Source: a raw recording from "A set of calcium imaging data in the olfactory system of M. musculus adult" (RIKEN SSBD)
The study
Two-photon GCaMP imaging in living adult mice of olfactory sensory neurons and of mitral/tufted cell dendrites in the olfactory bulb, under controlled nasal airflow and odor presentation. Across the collection, airflow rate, odor, dilution, and periodic versus continuous airflow vary.

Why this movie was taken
It is one trial of many, not chosen for what it shows. A tracheotomized mouse was given triethylamine (1:100, from the file name) with artificial sniffing, one cycle per 0.6 s (inferred). The field is olfactory bulb; the signal is inferred to come from mitral/tufted dendrites in glomeruli, expressing GCaMP3 (brighter when calcium rises). Both panels show the same 509 x 509 µm field. Left: fluorescence in gray. Right: dF/F against the mean of 48-53 s; black no change, red +30%, yellow +80%, white +150% or more, blue -25%, cyan -50%. There are 88 frames, 0.429 s apart (3-frame running mean), from 39.9 to 77.3 s of an 81 s recording. Stimulus times were not recorded; odor onset near 55 s is inferred from other sampled trials as well as possibly this one. Motion and bleaching are uncorrected, individual sniffs are not resolved, and fast flicker or banding may be aliasing.

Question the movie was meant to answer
Does fluorescence in this field change around odor presentation, and if so where, when, in which direction and for how long?

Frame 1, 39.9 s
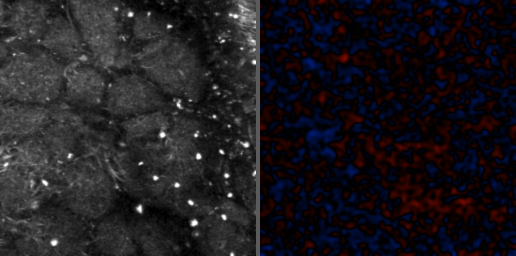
The glomerular layer of the olfactory bulb is at rest, several seconds before the likely odor onset. Rounded neuropil domains roughly 80-120 µm across, separated by dark seams, are glomeruli. In each, axons of sensory neurons sharing one odorant receptor release glutamate onto the apical dendritic tufts of mitral and tufted cells, while periglomerular and other local interneurons shape that drive by inhibition. The fine fibers between some domains are probably dendrites or other neurites. The scattered bright spots are about 10 µm wide and could be strongly labelled cell bodies or autofluorescent cells.

GCaMP3 presumably reports calcium entering the tufts through glutamate receptors and voltage-gated channels. Because the tracheotomy uncouples breathing from nasal flow, artificial sniffs set when triethylamine, a volatile amine, reaches the epithelium. The trial asks which glomeruli it excites or suppresses, and for how long.

For now no glomerulus stands out as strongly active. Most of the field fluctuates around its 48-53 s reference. One cluster of tufts sits slightly above that level and a smaller patch slightly below, which could reflect spontaneous or airflow-driven activity, or slow drift and bleaching.

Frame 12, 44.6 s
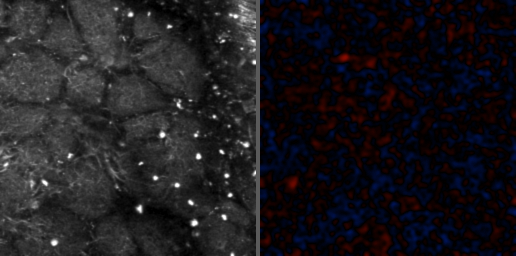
The glomerular layer is still idling, with no sustained activation or suppression. The tuft cluster that was slightly raised at 39.9 s has fallen back, and weak rises have come and gone elsewhere. The small patch of neuropil that began below reference rose modestly above it near 43.8 s, as did another patch among the lowest glomeruli. The first had faded by 44.6 s and the second had weakened. Such brief, reversible shifts argue against bleaching as their main cause. They could be spontaneous or airflow-driven calcium in the tufts, but they barely exceed the flicker, and aliased sniff-locked activity could look the same.

A compact spot among the fibres of the lower-left neuropil stays mildly raised from about 41.6 s, so it may be a spontaneously active juxtaglomerular cell or neurite. A cell-sized spot at a glomerular border falls to roughly 15% below reference at 42.5 s and is as far above it by 44.6 s. It changes brightness in place together with a short process, while nearby bright cells hold steady, so swings in one neuron's calcium are likelier than tissue movement. This variability is the background any triethylamine response must exceed.

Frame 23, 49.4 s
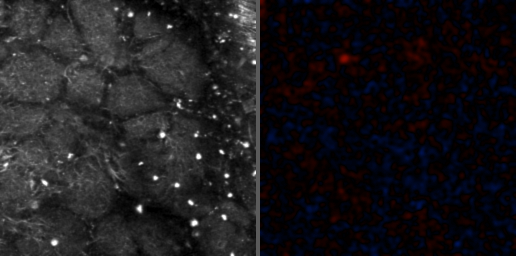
The glomerular layer remains at baseline, but a weak, coordinated fluctuation crossed part of it. Around 46.3-46.8 s, GCaMP3 signal rose slightly in the central neuropil, mostly below the small round central glomerulus. A few cell-sized foci rose more, one of them inside the round glomerulus that neighbours it. Most of this had gone by 47.6 s, when an upper-right glomerulus sat slightly below reference.

One possible cause is a brief shared input, such as airflow-driven sensory activity or spontaneous tuft bursting. However, the rise crosses glomerular borders, and the running mean could stretch a single raised frame to this length, so aliased sniffing fits as well. It comes well before the inferred odor onset.

The compact spot in the lower-left neuropil lost its rise by 47.6 s, ending a roughly 5-6 s elevation, as a transiently active cell or neurite might. The border cell dips again at 47.2 s and rises again by 49.3 s, repeating its first cycle after about 4.7 s. Rhythmic bursting in one juxtaglomerular neuron would look like this, although a faster rhythm near the frame rate could alias to the same period. The quieter field after 48 s is partly expected, because these frames belong to the reference.

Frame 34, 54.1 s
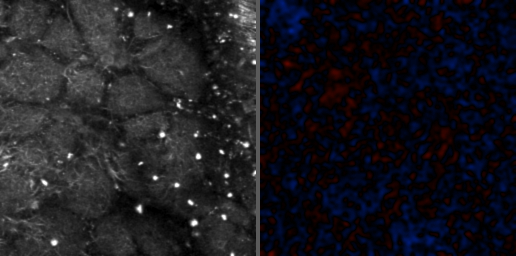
The glomerular layer still shows no sustained odor response, but its weak fluctuations now fit individual glomeruli. At 53.2-53.7 s, GCaMP3 signal rises by about 5% across the round neighbour of the small central glomerulus, and at 53.2 s also weakly in one of the lowest glomeruli, while the latter's neighbour falls below reference. By 54.1 s the round neighbour's rise is weaker and patchier, the lower rise has gone, the neighbouring dip persists and the glomerulus in the upper-left corner has dipped. The small central glomerulus itself stays at reference.

Because these patches follow glomerular outlines and differ in sign between neighbours, spontaneous or airflow-driven tuft activity becomes more plausible than uniform movement. The dips could reflect local inhibition or reduced sensory drive. Aliased sniffing remains possible, and the grainier variation partly follows from leaving the reference window.

The border cell falls once more, to its third trough at 52.8 s, then recovers toward reference by 54.1 s, so its slow rhythm continues. The lower-left spot rises at 50.2 s and dips by 51.9 s, so it is probably also an intermittently active juxtaglomerular cell or neurite. Each dip partly reflects a reference that includes the cell's own rise.

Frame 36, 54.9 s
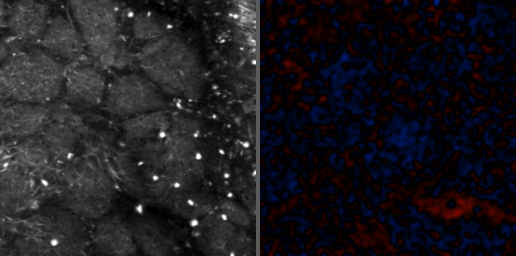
The lower-right neuropil shows the strongest GCaMP3 rise so far, possibly the first calcium entry driven by triethylamine. After nothing comparable at 54.5 s, a roughly 200 µm band at 54.9 s brightens along the dark seam and the dim neuropil beside it, while one of the lowest glomeruli rises weakly. A bright spot inside the band stays unchanged, as an autofluorescent or unresponsive cell would.

The timing fits the inferred onset, when sensory axons would begin exciting the tufts, and the running mean could dilute an abrupt start. However, the narrow band does not fill one glomerulus, so sniff-locked activity sampled line by line remains possible; persistence would favour an odor response.

The large domain below the small round central glomerulus falls about 5% below reference, and the round neighbour loses the rise it had at 53.2-53.7 s, while the upper-left corner dip fades. These changes are no larger than the earlier fluctuations, so they are not yet evidence of inhibition.

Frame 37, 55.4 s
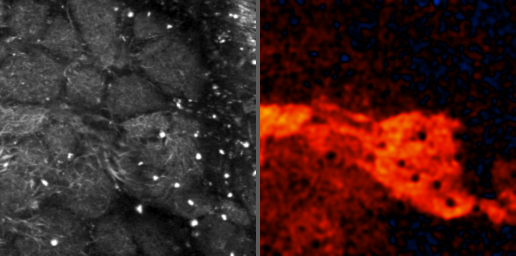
Triethylamine has probably now excited a subset of glomeruli: mitral/tufted tufts take up calcium as their sensory axons release glutamate. GCaMP3 rises by roughly 30-50% in the large glomerular domain below the small round central glomerulus, in one at the left edge, and along the fibres between them. The fibres may be dendrites of responding cells. The lower-left neuropil rises more weakly, while most upper glomeruli stay near baseline, as expected if only some receptor types are strongly driven.

The abrupt rise stops sharply at glomerular borders and brightens tuft texture in place, which argues against movement. Most bright spots stay unchanged, supporting autofluorescence or unresponsive cells.

The 54.9 s band now looks like the start of this response, probably cut off because line scanning caught the onset partway down a frame.

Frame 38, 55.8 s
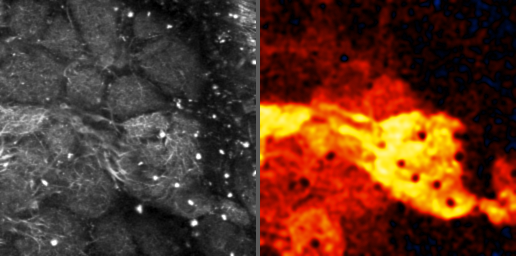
Triethylamine is now strongly driving the responding tufts and weakly recruiting others. GCaMP3 roughly doubles its rise, to about 85-90% in the left-edge glomerulus and the upper part of the large domain below the small round central glomerulus, and to about 60% toward that domain's lower-right end. This doubling is what the three-frame running mean would make of one abrupt step, so the real calcium entry was probably nearly complete within a frame or two, and sniff-by-sniff accumulation is not shown.

The fibres between the two domains brighten as much, as dendrites of activated mitral/tufted cells would, though the frames do not show which glomerulus they belong to. The small round glomerulus and the lower-left neuropil reach roughly 30%, and one of the lowest glomeruli about 40%. These could be weaker receptor matches at this concentration, or partly light from active tissue out of focus.

Most upper glomeruli and those at the lower right stay near baseline, without clear suppression. Activation persisting and growing within the same borders firmly favours an odor response over movement.

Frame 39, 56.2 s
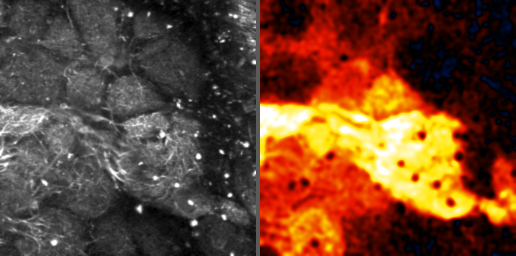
Triethylamine's drive is spreading from the strongly tuned glomeruli to weaker ones. Mitral/tufted tufts in the small round central glomerulus roughly double their GCaMP3 rise, from about 30% to 60%, while its round neighbour and some upper-left neuropil reach about 30%. Allowing for the running mean, the central glomerulus still starts a fraction of a second after the strongest ones. That delay is no longer than about one sniff and is expected if its receptors bind the odor less well and sensory input must build before tufts fire. Scattered light could add to the weakest rises, but the sharp step at the central glomerulus's outline suggests activity of its own.

The left-edge glomerulus, the fibres and the upper part of the large domain now reach 120-150%, whereas the domain's lower-right end, where the rise was first seen, reaches only about 75-80%. In the strong tufts the rise has come in three nearly equal steps since 54.9 s, as expected from an abrupt onset stretched by the running mean.

Glomeruli at upper right and lower right stay near reference, with no clear suppression.

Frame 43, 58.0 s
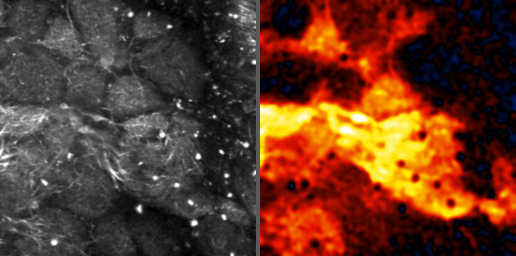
The responding glomeruli have passed their peak and now diverge, so triethylamine's drive is being reshaped locally. Around 56.2-56.7 s GCaMP3 crested in the left-edge glomerulus and the large domain, then fell from about 120-150% to roughly 70-110%. The small round central glomerulus crested slightly later and is back near 55-60%. Its round neighbour lost most of its 30% rise by 58.0 s while brighter tissue beside it stayed active, so scattered light alone cannot explain that brief response.

A small upper-left glomerulus does the opposite, climbing from about 30% to 50-60% within its own outline. This argues against simple odor withdrawal or a focus shift. Receptor adaptation, presynaptic inhibition of sensory terminals and interneuron feedback could drive the decline, and a slower receptor response or disinhibition the late rise.

A few fibres between the strong domains remain near 120-150%, perhaps dendrites of cells still firing or clearing calcium slowly. Dips at the upper left and upper right are too small to call suppression.

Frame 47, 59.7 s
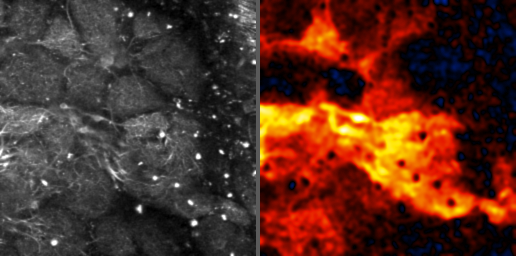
Weakly driven tufts are losing calcium faster than strongly driven ones, while the central glomerulus's round neighbour begins to slip below its resting level. The small round central glomerulus falls from about 55% to 25%, mostly by 58.8 s, whereas the large domain eases only to roughly 55-75% and the small upper-left glomerulus holds near 50%. Such unequal decay does not fit uniform bleaching; adaptation, presynaptic inhibition of weak inputs or interneuron feedback could produce it.

The round neighbour, raised about 35% at 56.7 s, starts to dip from 58.8 s and is a few per cent below reference by 59.7 s. Lateral inhibition could lower its tonic tuft calcium, or its sensory axons could be releasing less glutamate, which in other imaging accompanied nearly all such suppression [PMC8059884]. The large upper-right glomerulus shows no comparable change: its 1-3% deficit is no deeper than its fluctuations before the odor.

Two oval swellings on the "fibres" between the strong domains stay near or above 150%, the top of the display range. At roughly 25 by 15 µm with attached processes, they are more likely cell bodies, perhaps external tufted cells, in sustained firing or clearing calcium slowly.

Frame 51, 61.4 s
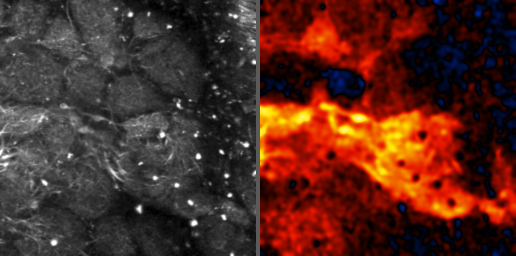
Triethylamine's excitation is settling into a slowly falling plateau, while suppression becomes clearer in the central glomerulus's round neighbour. The large domain and left-edge tufts hold near their earlier level until 60.5 s, then ease modestly by 61.4 s. Because GCaMP3 usually decays within about a second once calcium entry stops, such persistence suggests continuing sensory drive or sustained tuft firing.

The small round central glomerulus drops from about 25% to 12%, again losing a larger share of its response than the strong domains, and the small upper-left glomerulus now starts to decline too. The two oval cell bodies fall from about 150% to nearer 120%, so their calcium is also receding.

The round neighbour's dip deepens to roughly 5-10% below reference and fills most of its outline, while the upper-right glomerulus stays within its pre-odor range. That difference argues against uniform bleaching. Local inhibition or reduced sensory glutamate release could hold its tufts down, and less scattered light from the fading central glomerulus could contribute.

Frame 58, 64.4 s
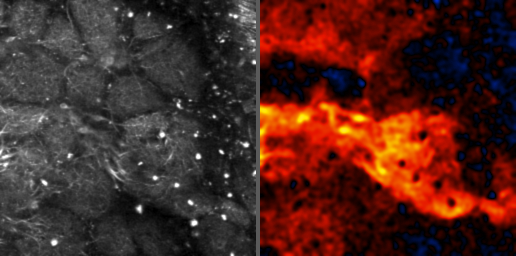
Triethylamine's excitation persists as a slowly sagging plateau, so sensory axons are probably still driving the strong glomeruli about 9 s after the inferred onset. GCaMP3 in the large domain and left-edge tufts eases only modestly, to roughly 40-60%, and the two oval cell bodies stay near 90%, still above most tufts around them.

The decline is rippled: the large domain brightens at 61.8 and 63.5 s and weakens between and after. This spacing is close to the 1.5 s rhythm that 0.6 s sniffs would produce when aliased at this frame rate, so part of the plateau is probably sniff-locked calcium entry.

The small upper-left glomerulus keeps losing its late response, reaching about 28%, while the glomerulus in the upper-left corner does the opposite. Nearly silent when its neighbour peaked at 58 s, it has climbed slowly to about 20%, so it is probably recruited by repeated sniffs, as some facilitating glomeruli are in other work [PMC8059884]. The small round central one stays near 10%. The round neighbour's dip becomes shallower and patchier after 64.0 s, which could be ripple or easing suppression. The upper-right glomerulus stays near its pre-odor level.

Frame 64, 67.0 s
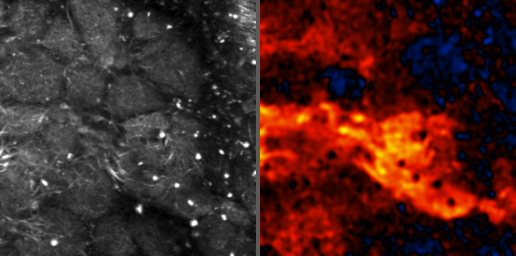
Triethylamine's excitation persists, while suppression of the weakly driven round neighbour holds instead of ending. Its GCaMP3 dip, patchy at 64.4 s, fills most of its outline again from 65.7 s and is roughly 5-10% deep. Sustained lateral inhibition, by interneurons that strong glomeruli recruit, could hold tuft calcium below its resting level, and so could a lasting reduction in its sensory glutamate. The upper-right glomerulus darkens by only about 2%, no more than it did before the odor, so it gives no second clear case of suppression.

The large domain and left-edge tufts sag only slightly, with the domain brightening again at 64.8 and 66.6 s. This repeat at about 1.8 s again fits aliased sniff-locked drive. At 66.6 s the round neighbour stays low while the strong tufts brighten, so neither a field-wide brightness change nor loss of scattered light easily explains its dip.

The two oval cell bodies remain more active than most nearby tufts, at roughly 75-90%. The small upper-left glomerulus fades to about 23% and the corner glomerulus slips back to about 12%. Nothing yet indicates odor withdrawal.

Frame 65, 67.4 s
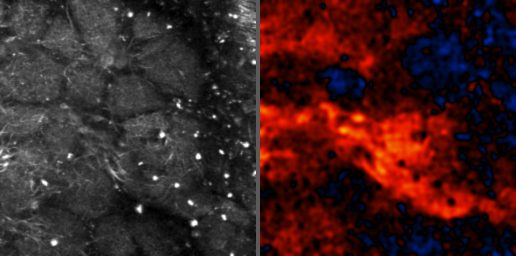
Calcium falls in all the strongly driven tufts at once, so triethylamine's drive is either weakening or at a low point of its ripple. In a single frame, GCaMP3 in the large domain drops from about 25-55% to 15-40%, the left-edge tufts dim similarly, and the two oval cell bodies fall from roughly 80% to 60-65%. The neuropil below and left of the large domain loses its faint rise and dips patchily to or just under reference.

The suppressed round neighbour barely changes and the small upper-left glomerulus holds near 25%, while the corner glomerulus rises slightly, so a uniform loss of brightness is unlikely. Probably less glutamate is reaching the driven tufts, as odor withdrawal would produce, with the running mean softening a sharper fall. However, the strong tufts last brightened at 66.6 s, so an aliased sniff trough fits too. Recovery near 68.3 s would favour ripple; continued decline would favour odor offset.

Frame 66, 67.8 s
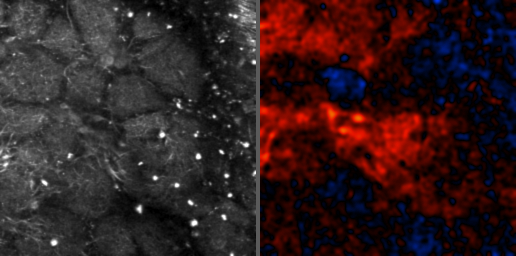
Triethylamine's drive is now probably ending: the strong tufts keep losing calcium, past any earlier ripple trough. GCaMP3 in the upper part of the large domain falls from about 35% to 20%, and the left-edge tufts dim similarly. With less sensory glutamate, calcium clearance would outpace entry. Odor offset is therefore favoured over a sniff trough, about 12 s after the inferred onset, though the expected brightening near 68.3 s is still untested.

The domain's lower-right end, first to rise, also falls most, from about 25% to 6%. An abrupt offset caught partway down a line-scanned frame and spread by the running mean would produce this, so the order need not reflect faster clearance there. The two oval cell bodies remain brightest, near 45-50%.

The upper-left corner glomerulus runs against this, rising from about 12% at 67.0 s to 20% as the strong tufts fade. That argues against uniform dimming and could reflect release from inhibition or an OFF response, which some juxtaglomerular neurons show in other imaging [PMC3578271]. The round neighbour's suppression also persists, perhaps because inhibition outlasts excitation, although less scattered light may help.

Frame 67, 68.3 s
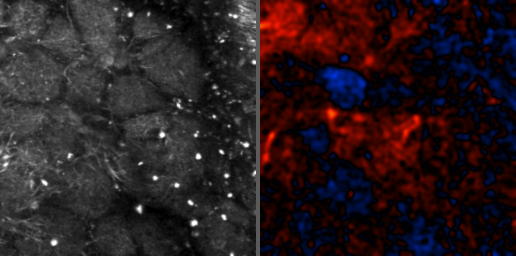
Triethylamine's drive has probably ended: the strong tufts keep losing calcium at the moment when ripple predicted recovery. GCaMP3 in the upper part of the large domain falls from about 20% to 12%, and most left-edge tufts approach reference. About three frames of continuous decline favour odor offset near 67 s, with clearance now outpacing calcium entry.

Individual neurons shut down unequally. The two oval cell bodies drop from about 45-50% to near 30%, weakening the idea that they simply clear calcium slowly. An angular junction of processes beside them stays near 45%, and a curved process by the left edge also stays raised, so these may still be firing or be slower to clear calcium.

The round neighbour's dip nearly doubles in this frame, from about 8% to 14% below reference, and a compact patch beside the left-edge glomerulus, raised about 20% at 67.0 s, also falls below it. Both deepen just as the surrounding excitation fades. Lingering inhibition or hyperpolarization may be unmasked, and losing scattered light would help. The upper-left corner glomerulus stays near 23%, again arguing against uniform dimming.

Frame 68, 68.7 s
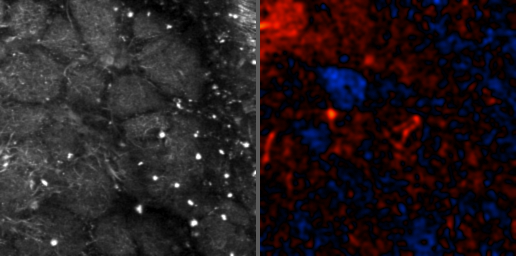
Triethylamine-driven calcium has nearly cleared from the broad tuft neuropil, leaving a sparse set of neurites and cells still active. GCaMP3 in the large domain falls to near reference, which strengthens the case for odor offset near 67 s and fits clearance over roughly a second plus running-mean blur.

With that haze gone, a forked process in the domain stays near 30%, and the "angular junction" holds near 45-50%. The latter is now a compact spot about 20 µm across at the head of a thick process, so it could be a cell body or a swollen dendrite. Both may still be firing or buffering calcium slowly, whereas the two oval cell bodies lose most of their remaining rise.

The upper-left corner glomerulus holds near 20%, while the small upper-left glomerulus beside it, the late responder, has faded to about 10%. Afterdischarge, an OFF response or slower odor clearance could keep the corner glomerulus active. Suppression of the round neighbour persists almost unchanged at about 14%. Losing scattered light could only unmask such a below-reference dip, so lingering inhibition, reduced tonic sensory input or slow drift is likelier.

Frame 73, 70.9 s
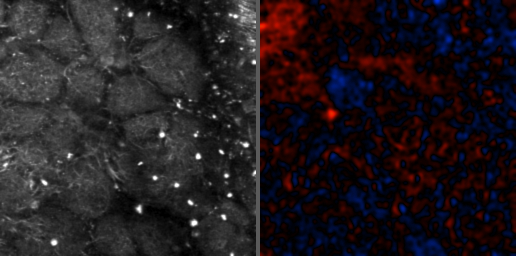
Triethylamine's drive has almost certainly stopped, and its inhibitory aftermath is now lifting. The strong tufts stay near reference for over 2 s, longer than one ripple cycle, without rebrightening, and the left-edge and forked processes fade by about 69.6 s, so they were probably only clearing calcium late.

The round neighbour's suppression holds near 14% until about 70.0 s, then becomes shallower and patchier, while the dip beside the left-edge glomerulus largely breaks up by 70.4 s. This recovery argues against slow drift: bleaching would not reverse. Local inhibition or reduced sensory drive that outlasts excitation and then wanes fits better.

The compact soma or dendrite below the round neighbour stays near 40%, about 4 s after offset, so continued firing is likelier than slow clearance alone. The corner glomerulus declines slowly, to about 15%, after the small upper-left glomerulus beside it has nearly reached reference. A faint rise instead spreads from a spot at the upper-right glomerulus's border into its tufts, and the large left glomerulus rises slightly. Both barely exceed flicker, so rebound is only one possibility.

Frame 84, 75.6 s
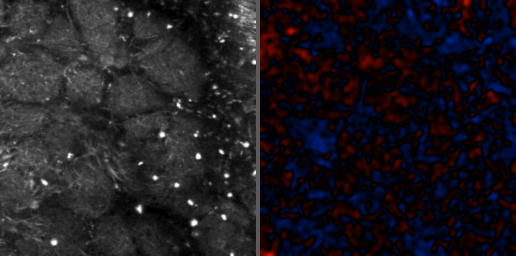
The glomerular layer has largely returned to its pre-odor state, as lingering excitation and inhibition both wind down without the strong tufts rebrightening. The round neighbour's suppression becomes patchy at 71.7 s and is almost gone by 72.6-73.4 s. A weak rise within its outline at 74.7 s has partly faded by 75.6 s, too briefly to establish rebound. This recovery, about 6 s after odor offset, further supports a waning suppression over bleaching.

The compact soma or dendrite below it fades from about 40% to near reference by 74.7 s, so its probable afterdischarge has ended. The corner glomerulus fades slowest, from about 15% to 5%, perhaps from late odor clearance or prolonged tuft firing. The small upper-left glomerulus, by contrast, has slipped a few per cent below reference.

The 70.9 s rises at the left and upper right mostly disappear by 71.7 s, weakening the rebound idea. The patch beside the left-edge glomerulus that dipped just after offset sinks again, to roughly 10% below reference by 75.6 s. Strongly driven during the odor, it may be showing a post-excitatory undershoot or reduced tonic input, although a small focus shift remains possible.

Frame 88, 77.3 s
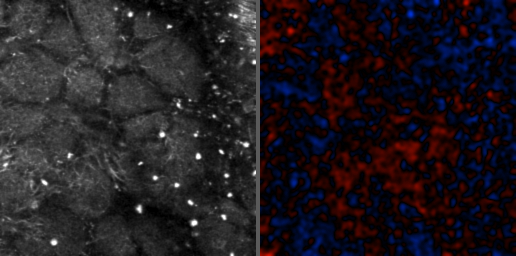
The glomerular layer stays near its pre-odor state, and its tufts show ordinary fluctuation again instead of a renewed triethylamine response. GCaMP3 in the large domain that responded most stays at reference until 76.4 s, then rises by about 5%, locally 10%, at 77.3 s, spilling across the neighbouring fibres. The round neighbour, suppressed during odor, brightens by a few per cent from 76.9 s. These rises are less than a tenth of the odor peak and resemble the coordinated fluctuation at 46.3-46.8 s, so spontaneous or airflow-driven calcium entry is likely, although aliased sniffing fits too. The movie ends here, so rebound cannot be tested.

The late dip beside the left-edge glomerulus shrinks after 76.0 s, which argues against a lasting focus shift, and a weak dip appears in the large left glomerulus. The upper-left corner glomerulus stays barely raised. The border cell that swung slowly before the odor is again falling, with peaks about 5 s apart late in the trial, so its rhythm apparently outlived the stimulus.

Across the trial, strong glomeruli were excited from about 55 to 67 s. Weaker ones responded briefly, late or slowly, and one was suppressed, most deeply just after the odor ended.

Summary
Sensory axons sharing one odorant receptor excite mitral/tufted dendrites within a glomerulus, while local interneurons restrain them and their neighbours. GCaMP3 reports the resulting calcium, presumably in the tufts. From 39.9 to 54.5 s, glomeruli showed only weak, reversible fluctuations. Triethylamine probably began driving tufts abruptly at 54.9-55.4 s. The large domain below the small round central glomerulus and the left-edge glomerulus rose to about 80-150% by 56.2-56.7 s, then sagged through a rippled plateau until about 67 s. The central glomerulus responded slightly later, more weakly and faded sooner. A small upper-left glomerulus peaked late, near 58 s, and the corner glomerulus beside it climbed slowly to about 20%. The central glomerulus's round neighbour rose briefly, then fell slightly below reference from about 59 s and most deeply just after the odor. Adaptation, changing sensory input and presynaptic or lateral inhibition could all shape these differences. After about 67 s, the strong tufts cleared calcium within roughly 2 s. Suppression, the corner glomerulus and a few cells or neurites outlasted them, and by 75-77 s the layer was near baseline.

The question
Yes, fluorescence changes, and the movie answers the question clearly for excitation. The large domain, left-edge glomerulus and intervening cells and fibres brighten from 54.9-55.4 s, peak near 56.5 s and stay raised until about 67-68.7 s (frames 55.4, 61.4 and 67.8 s); 77.3 s shows recovery. Decreases are answered for one glomerulus: the round neighbour sits about 5-8% below reference during the odor, about 14% below from 68.3 to 70.0 s, and recovers by about 73 s. The upper-right glomerulus never falls further than it did before the odor. Sharp glomerular borders, unequal time courses and almost no lateral displacement argue against movement or bleaching as the main cause. Percentages are minima because the detector offset was not removed. Odor timing is only inferred, and one trial without a blank cannot separate triethylamine from an airflow or valve effect.

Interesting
1. The round neighbour switches from weak excitation (about 35% at 56.7 s) to suppression that deepens at odor offset and lasts some 5 s more. Interneurons recruited by strong glomeruli could do this, with scattered light hiding part of the dip during the odor. In glutamate imaging, however, nearly all mitral/tufted suppression accompanied reduced glutamate input [PMC8059884]. I am confident of the sequence, unsure of the cause. Repeat trials, GABA receptor blockers and sensory-terminal or glutamate imaging would separate the two.

2. Two adjoining upper-left glomeruli follow different clocks. The small one climbs while the strong ones decline, peaks near 58 s and is gone by about 71 s. The corner one ramps slowly, rises again from about 12% to 22% as the strong tufts shut off, and fades slowest. Slow odor access, a low-affinity receptor, disinhibition or an OFF response could explain this. I am confident of the timing, unsure of the cause. Varying airflow, dilution and odor duration while imaging their sensory axons would help.

3. Two oval cell bodies near the strong domains outshine most tufts during the plateau, and a compact soma or dendrite stays active about 4 s after offset. They may be external tufted cells that prolong glomerular output. Another border cell swings by about 15% each way roughly every 4.7 s before the odor, in place, and similar swings continue afterwards. This may be slow bursting, or a faster rhythm aliased by the frame rate. Cell-type labelling, faster scans and targeted recordings would test their identity and whether they fire.

